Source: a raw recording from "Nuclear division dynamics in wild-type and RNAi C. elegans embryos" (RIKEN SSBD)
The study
A collection of 3D time-lapse recordings of early C. elegans embryos, either wild type or with one gene silenced by RNAi, made to measure nuclear division dynamics. No paper accompanies this record.

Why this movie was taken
It is one recording of many, not chosen for what it shows, and may be uneventful. It shows one embryo after RNAi of T12D8.6; the record does not say what this gene does. Imaging is label-free DIC, so there are no fluorescent markers and grey levels are optical contrast. The six panels are six focal planes of the same embryo, 3.5 µm apart, in reading order, so a nucleus can pass from one panel to the next. There are 180 frames, 40 s apart, from 0 to 119.3 min; time since fertilisation is not recorded. Stated scale 0.158 µm per pixel. Anterior is not marked. Each frame was shrunk and divided by its median brightness, so overall brightness changes cannot be read. 23 frames are missing and appear black; these are gaps in the copy, not events. Material between or beyond the six planes is not seen in focus.

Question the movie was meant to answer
When and where do nuclei divide in an early embryo with T12D8.6 silenced, and how does this compare with wild type?

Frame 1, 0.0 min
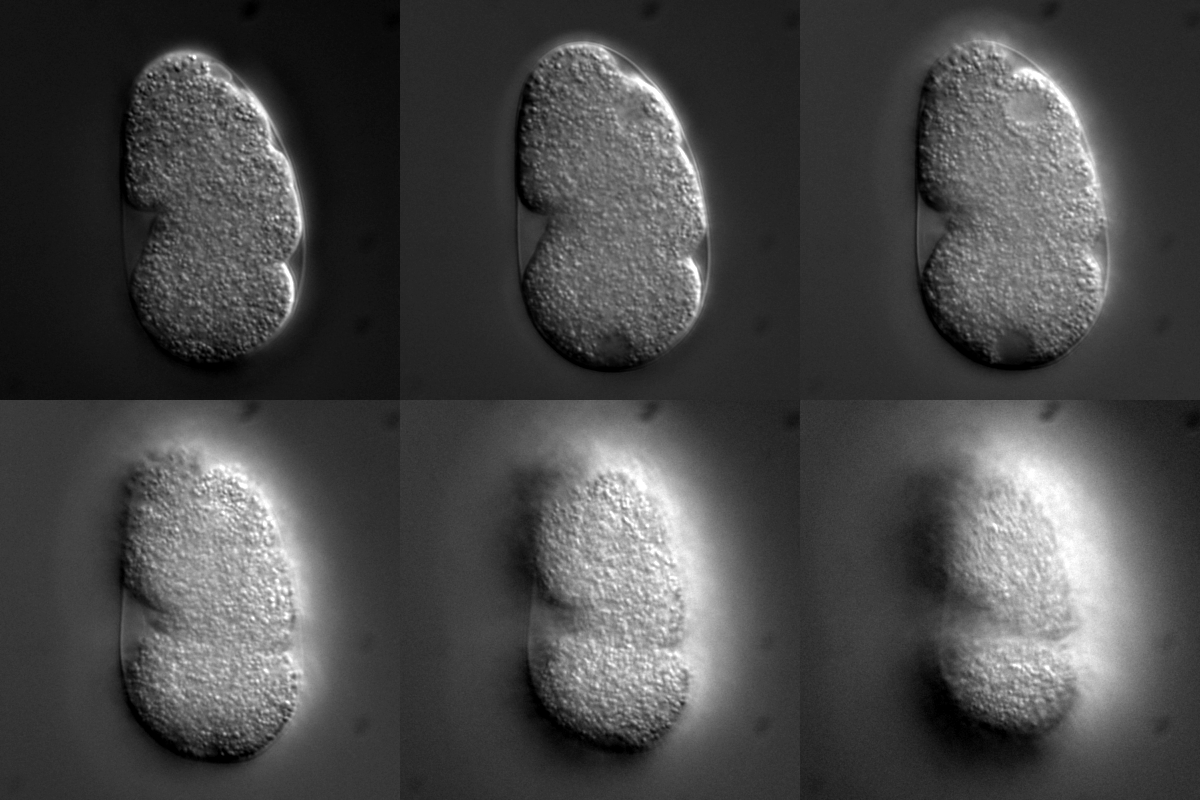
This is a one-cell C. elegans embryo inside its eggshell, in the polarising phase before first mitosis. Normally, sperm centrosomes mark the posterior, actomyosin flows toward the anterior and carries the anterior PAR proteins with it, and the two pronuclei meet, centre and rotate with their centrosomes. An off-centre spindle then produces a large AB and a smaller P1, which divide asynchronously. In DIC, yolk and lipid granules texture the cytoplasm, while nuclei exclude them and look smooth.

Here the pronuclei are still far apart: one smooth disc lies near the upper end and the other against the cortex at the lower end. A deep pseudocleavage furrow indents both sides, and the cortex above it is notched while the lower cap is smooth. Together with a small clear body under the shell near the upper pronucleus, probably a polar body, this suggests that the upper end is anterior and holds the oocyte pronucleus, with the sperm pronucleus posterior.

The experiment asks whether silencing T12D8.6 alters the timing or placement of divisions. From memory, this gene is annotated as mlc-5, a myosin essential light chain. If so, the strong furrow means cortical contractility has not been abolished, through incomplete knockdown or otherwise.

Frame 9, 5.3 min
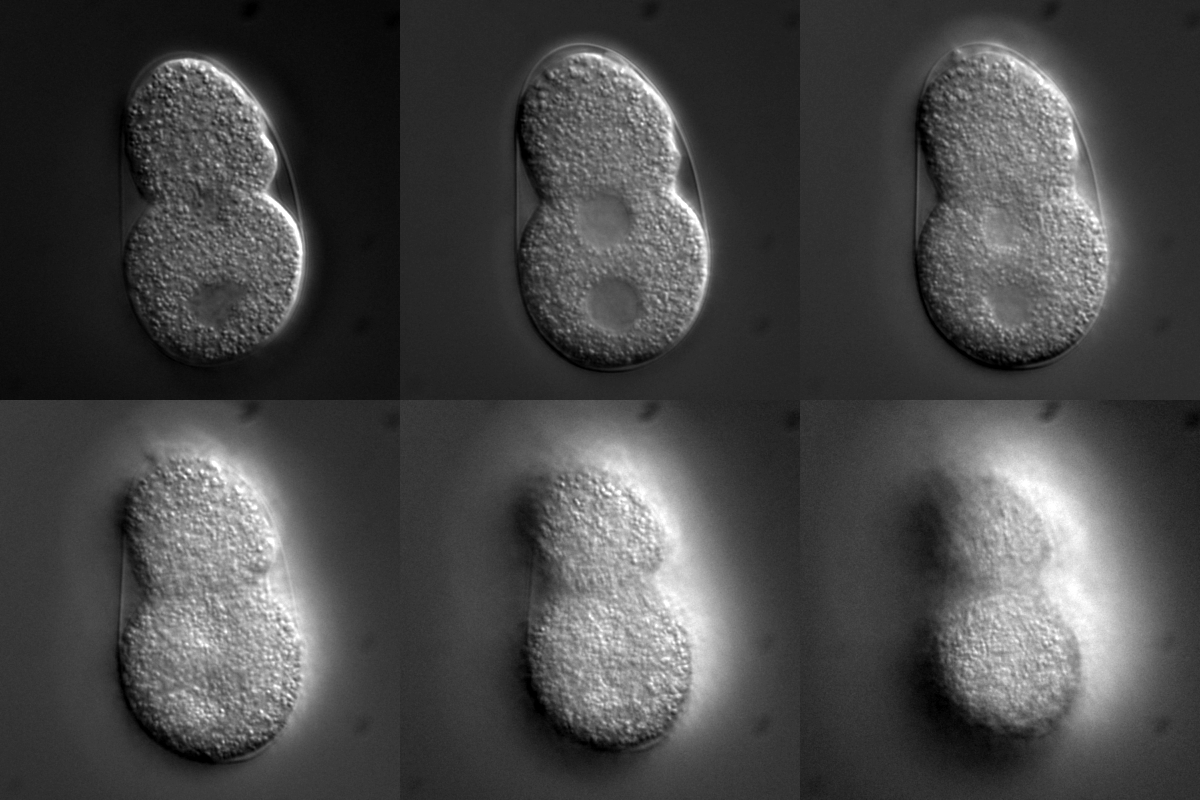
The pronuclei are migrating toward each other but have not yet met. The upper pronucleus creeps at first, then speeds up sharply after 3.3 min, passes through the neck of the pseudocleavage furrow and closes to within less than a nuclear diameter of its partner. The lower pronucleus stays at the cortex until about 3.3 min, then moves a short way inward. This asymmetry supports the proposed axis. In wild type, the oocyte pronucleus is captured by sperm-aster microtubules and hauled posteriorly by dynein, while growth of the asters helps push the sperm pronucleus off the cortex.

The sperm pronucleus has swollen to nearly match the oocyte pronucleus, probably through decondensation and nuclear import, with DNA replication likely under way.

The furrow becomes more even and shifts anteriorly, so the smooth posterior lobe enlarges as the anterior one shrinks from the shell. Continued anterior-directed actomyosin flow would explain this, and indicates that substantial contractility remains. No mitosis has started.

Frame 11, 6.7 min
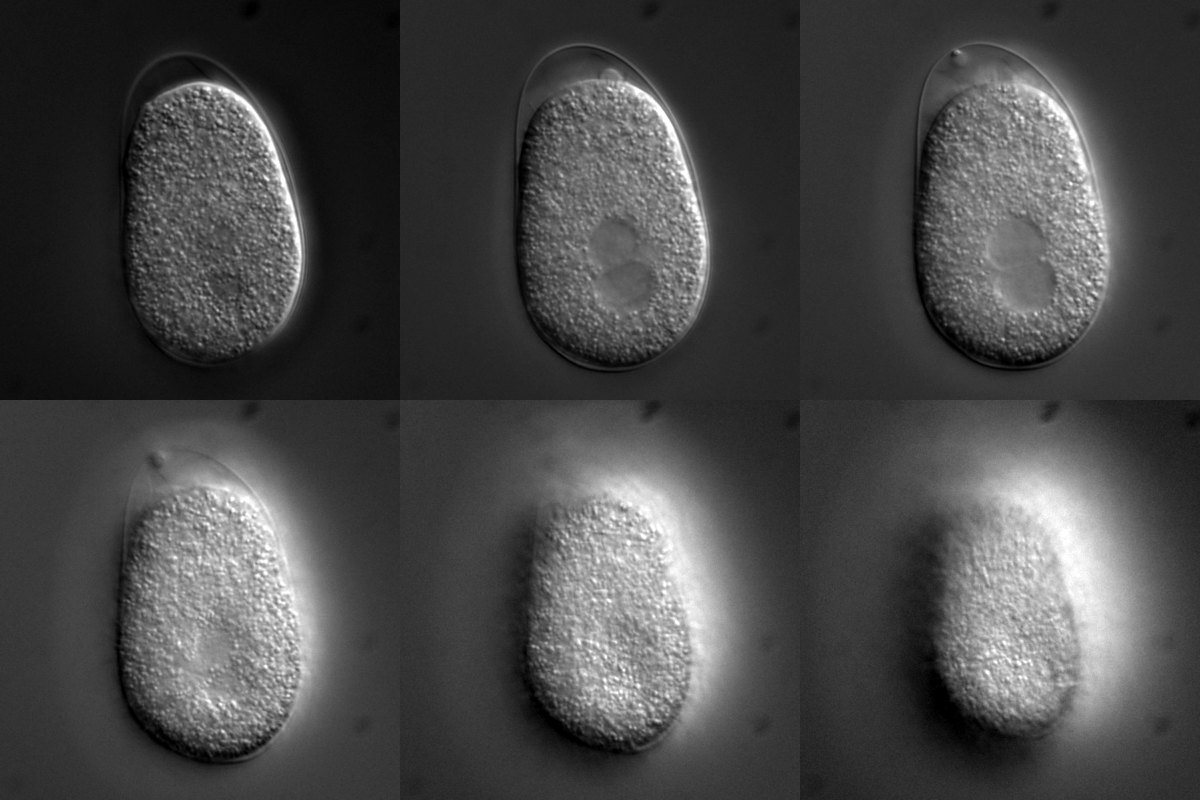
The pronuclei have met in the posterior half and the pair is starting to centre. The oocyte pronucleus covers the last gap by 6.0 min, while its partner barely moves, fitting dynein-driven hauling along sperm-aster microtubules. The joined pair then shifts roughly 2 µm anteriorly by 6.7 min. Both nuclei remain smooth with a distinct boundary between them, so the envelopes have not visibly broken down. They still lie nearly end to end along the long axis, so centrosomes at their junction would probably sit crosswise, with rotation still to come.

The pseudocleavage furrow collapses at the same time, mostly within 40 s. As the waist refills, the anterior cortex retreats from the shell, probably redistributing a constant volume as cortical tension evens out. In wild type, the furrow likewise regresses around pronuclear meeting, so its timing looks normal here.

Retraction exposes two small anterior bodies, one at the shell and one on the embryo, probably the two polar bodies, strengthening the axis assignment.

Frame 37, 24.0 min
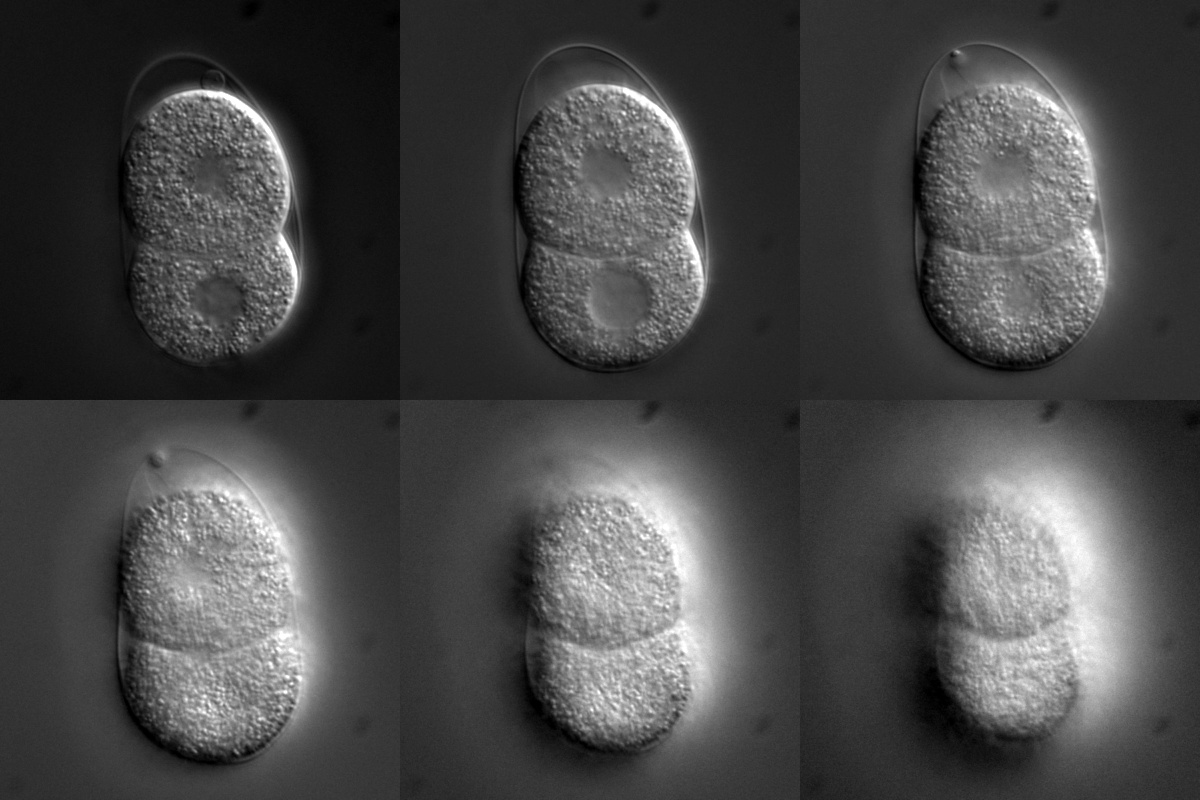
The zygote has completed its first mitosis and made AB and P1, and AB is now entering the next mitosis first. The pronuclear pair turns as it centres: nearly end to end at 6.7 min, oblique at 7.3 min and side by side across mid-embryo by 8.7 min. This is the expected rotation of the nucleus–centrosome complex, which brings the unseen centrosomes onto the long axis. By 12.7 min the nuclear discs are gone, a clear zone lies along that axis and the furrow is cutting in, so the spindle was aligned lengthwise. A complete boundary by 15.3 min leaves AB clearly larger, as expected from PAR-dependent posterior pulling on the spindle. Cytokinesis succeeds, so contractile myosin still works.

The daughter nuclei reform and swell into smooth discs by 21.3 min, probably through import and replication. AB's outline is briefly slanted at 18.0 min, then both cells round up and AB bulges into P1, probably reflecting changing cortical tension.

At 24.0 min AB's nucleus is smaller and ragged, suggesting envelope breakdown, while P1's is large and crisp. This lag fits the normal asynchrony, which PAR polarity sets through PLK-1 enrichment in AB and checkpoint delay in P1.

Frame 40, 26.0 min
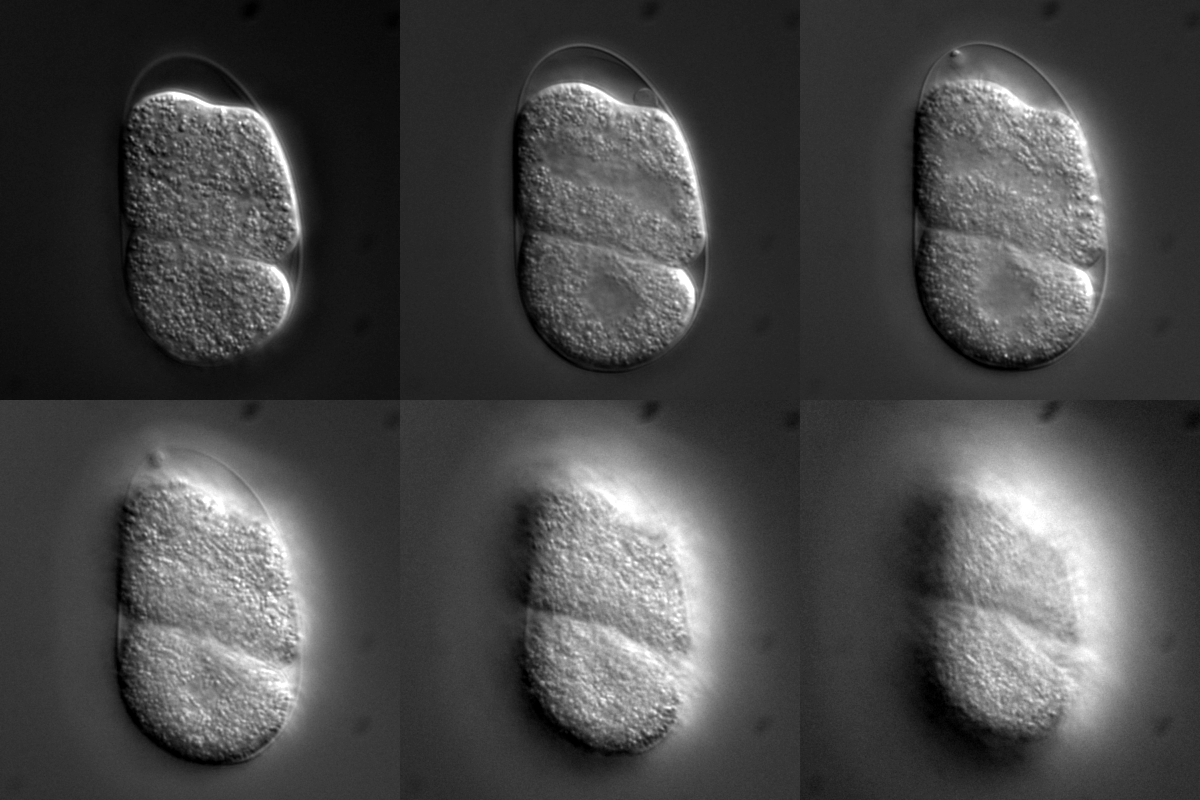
AB has gone through most of mitosis and is starting cytokinesis, while P1 is only now entering mitosis. AB's nucleus shrinks further by 24.7 min and loses its disc by 25.3 min as the cell flattens. At 26.0 min a granule-poor band crosses AB's width, probably the spindle and asters in anaphase. This transverse axis is normal for AB, whose centrosomes do not make the PAR-dependent rotation seen in P1. The anterior cortex dents between the spindle ends, fitting RhoA-driven actomyosin furrowing and arguing again that contractility persists.

The band tilts between 25.3 and 26.0 min, and AB skews with it: one side advances anteriorly while the other presses into P1, slanting their boundary. The elongating spindle is probably too long for the shell's width, so the posterior-leaning end would become ABp and the other ABa.

P1's nucleus stays crisp to 25.3 min, then looks smaller and ragged, as AB's did at 24.0 min. That lag of about 2 min resembles wild type.

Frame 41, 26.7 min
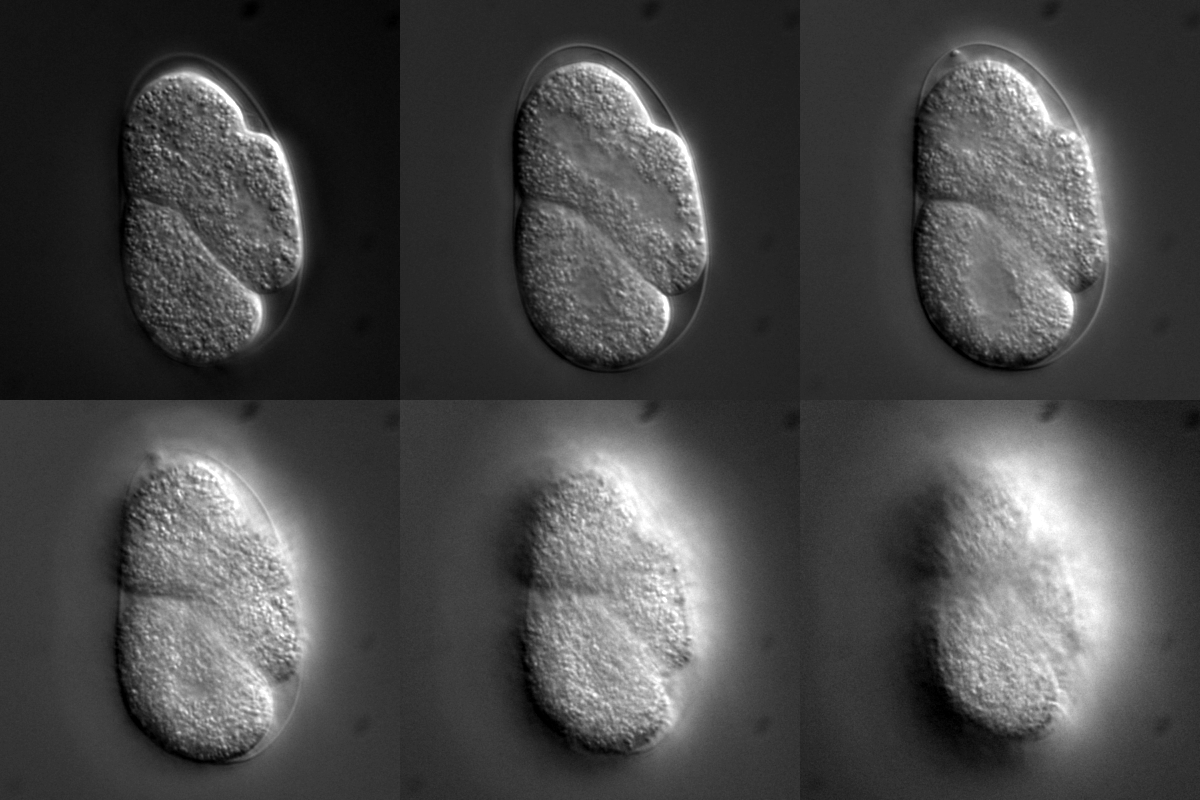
AB's spindle has swung from mostly crosswise to steeply oblique within 40 s, carrying the dividing cell with it. Its granule-poor zone is now long and diagonal. The future ABa end fills the gap at the anterior pole, while the future ABp end slides posteriorly along the shell and pushes P1 toward the opposite side. This fits anaphase elongation within a narrow shell, but a second explanation is possible: chiral counter-rotating actomyosin flows arise in dividing AB-lineage cells and drive spindle skews there (PMC7394549). Cortical flow is not visible here, so the movie cannot separate the two. Because ABp normally marks dorsal, the side it occupies is probably becoming dorsal.

The shallow anterior dent has sharpened into a notch between the two AB halves, so actomyosin furrowing is advancing. No matching indentation is visible on the side facing P1, and AB is not yet divided. One-sided ingression is also common in wild type.

P1's round nucleus has given way to an elongated clear area roughly along the cell's long axis, probably an early mitotic spindle after envelope breakdown. That orientation fits PAR-dependent centrosome rotation, though the rotation itself is not resolved.

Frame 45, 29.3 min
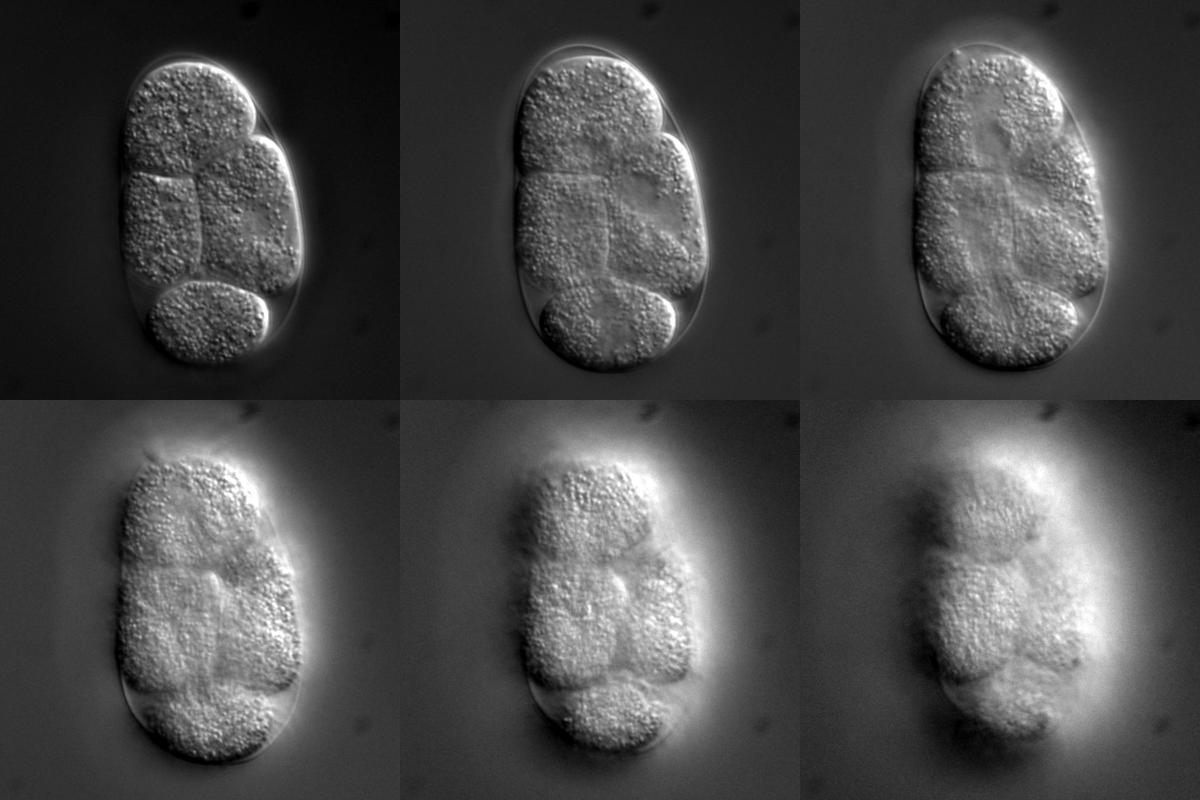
The embryo has reached the four-cell arrangement, although P1's division is probably still being finished. AB furrows first: by 27.3–28.0 min its notch deepens and ABa rounds off from ABp in the farther planes. P1 meanwhile stretches lengthwise along the flank opposite ABp, as expected for anaphase elongation, and remains undivided at 28.0 min.

By 29.3 min P1 has pinched into a larger EMS and a smaller P2 at the posterior pole. A granule-poor column still runs through the neck between them in the middle planes, probably the late spindle midzone, so the actomyosin ring may not have closed completely. P1's furrow thus trails AB's by about 2–3 min, close to wild type, and the size difference fits continued PAR-dependent spindle displacement.

EMS lies opposite ABp, supporting a ventral assignment for that side. ABp reaches P2 while ABa does not; in wild type, that contact lets P2's APX-1 activate the Notch receptor GLP-1 in ABp alone.

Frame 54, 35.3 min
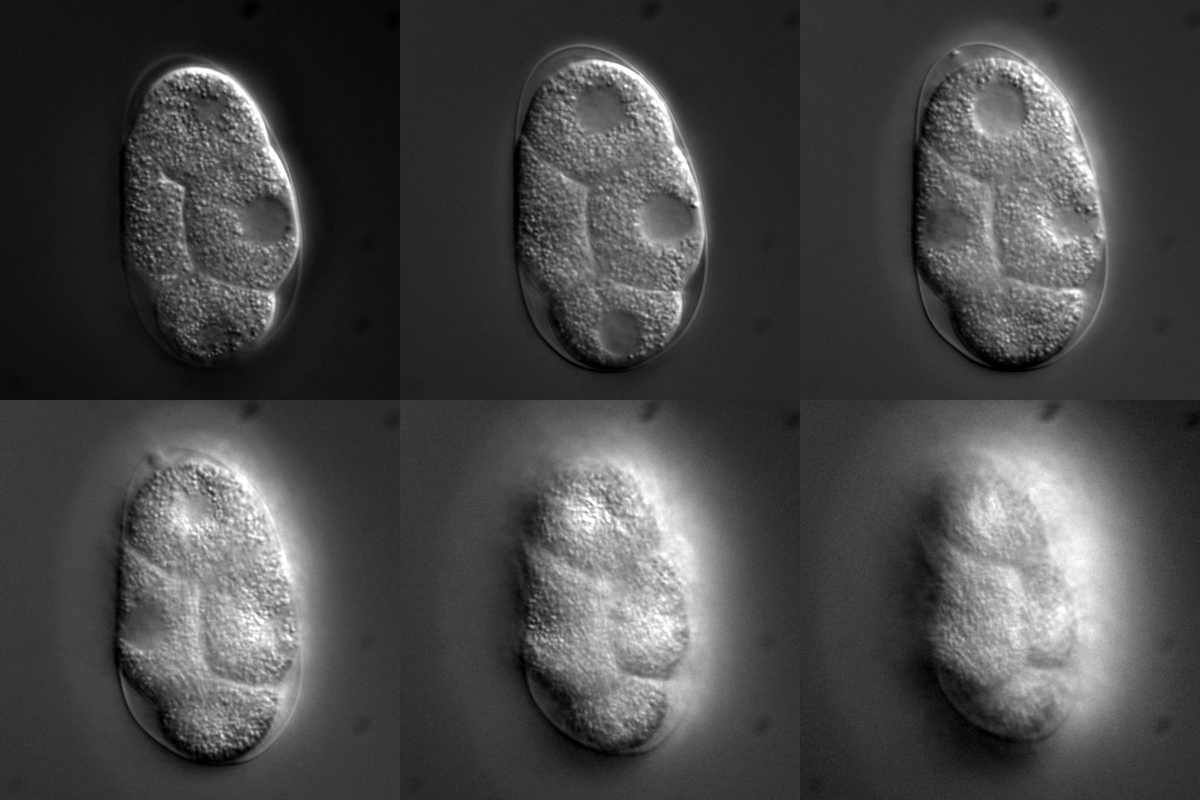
The four-cell embryo has left mitosis and entered interphase, with one nucleus rebuilt in each cell. The AB daughters lead: ABp's nucleus is recognisable by about 30.0 min and ABa's by 30.7 min, followed by P2's at 31.3 min and EMS's by about 32 min, so the P1 daughters keep the lag set by their parent's later mitosis. All then swell, probably through nuclear import and decondensation, with rapid DNA replication likely under way as there is little or no G1. Their discs remain smooth at 35.3 min, so no next-round mitosis is visible. P2's nucleus is smaller than ABa's, matching its smaller cell, and shifts toward the posterior pole.

The rounded mitotic cells also relax and flatten together: the ABa–ABp notch shallows, ABa's border with EMS becomes oblique, and ABp seats broadly against P2. Falling cortical tension and adhesion probably drive this, and the broad contact suits ABp–P2 Notch signalling.

Separate nuclei in EMS and P2 show that P1's chromosomes segregated, but part of their boundary is hard to trace, so complete cytokinesis remains likely rather than proven.

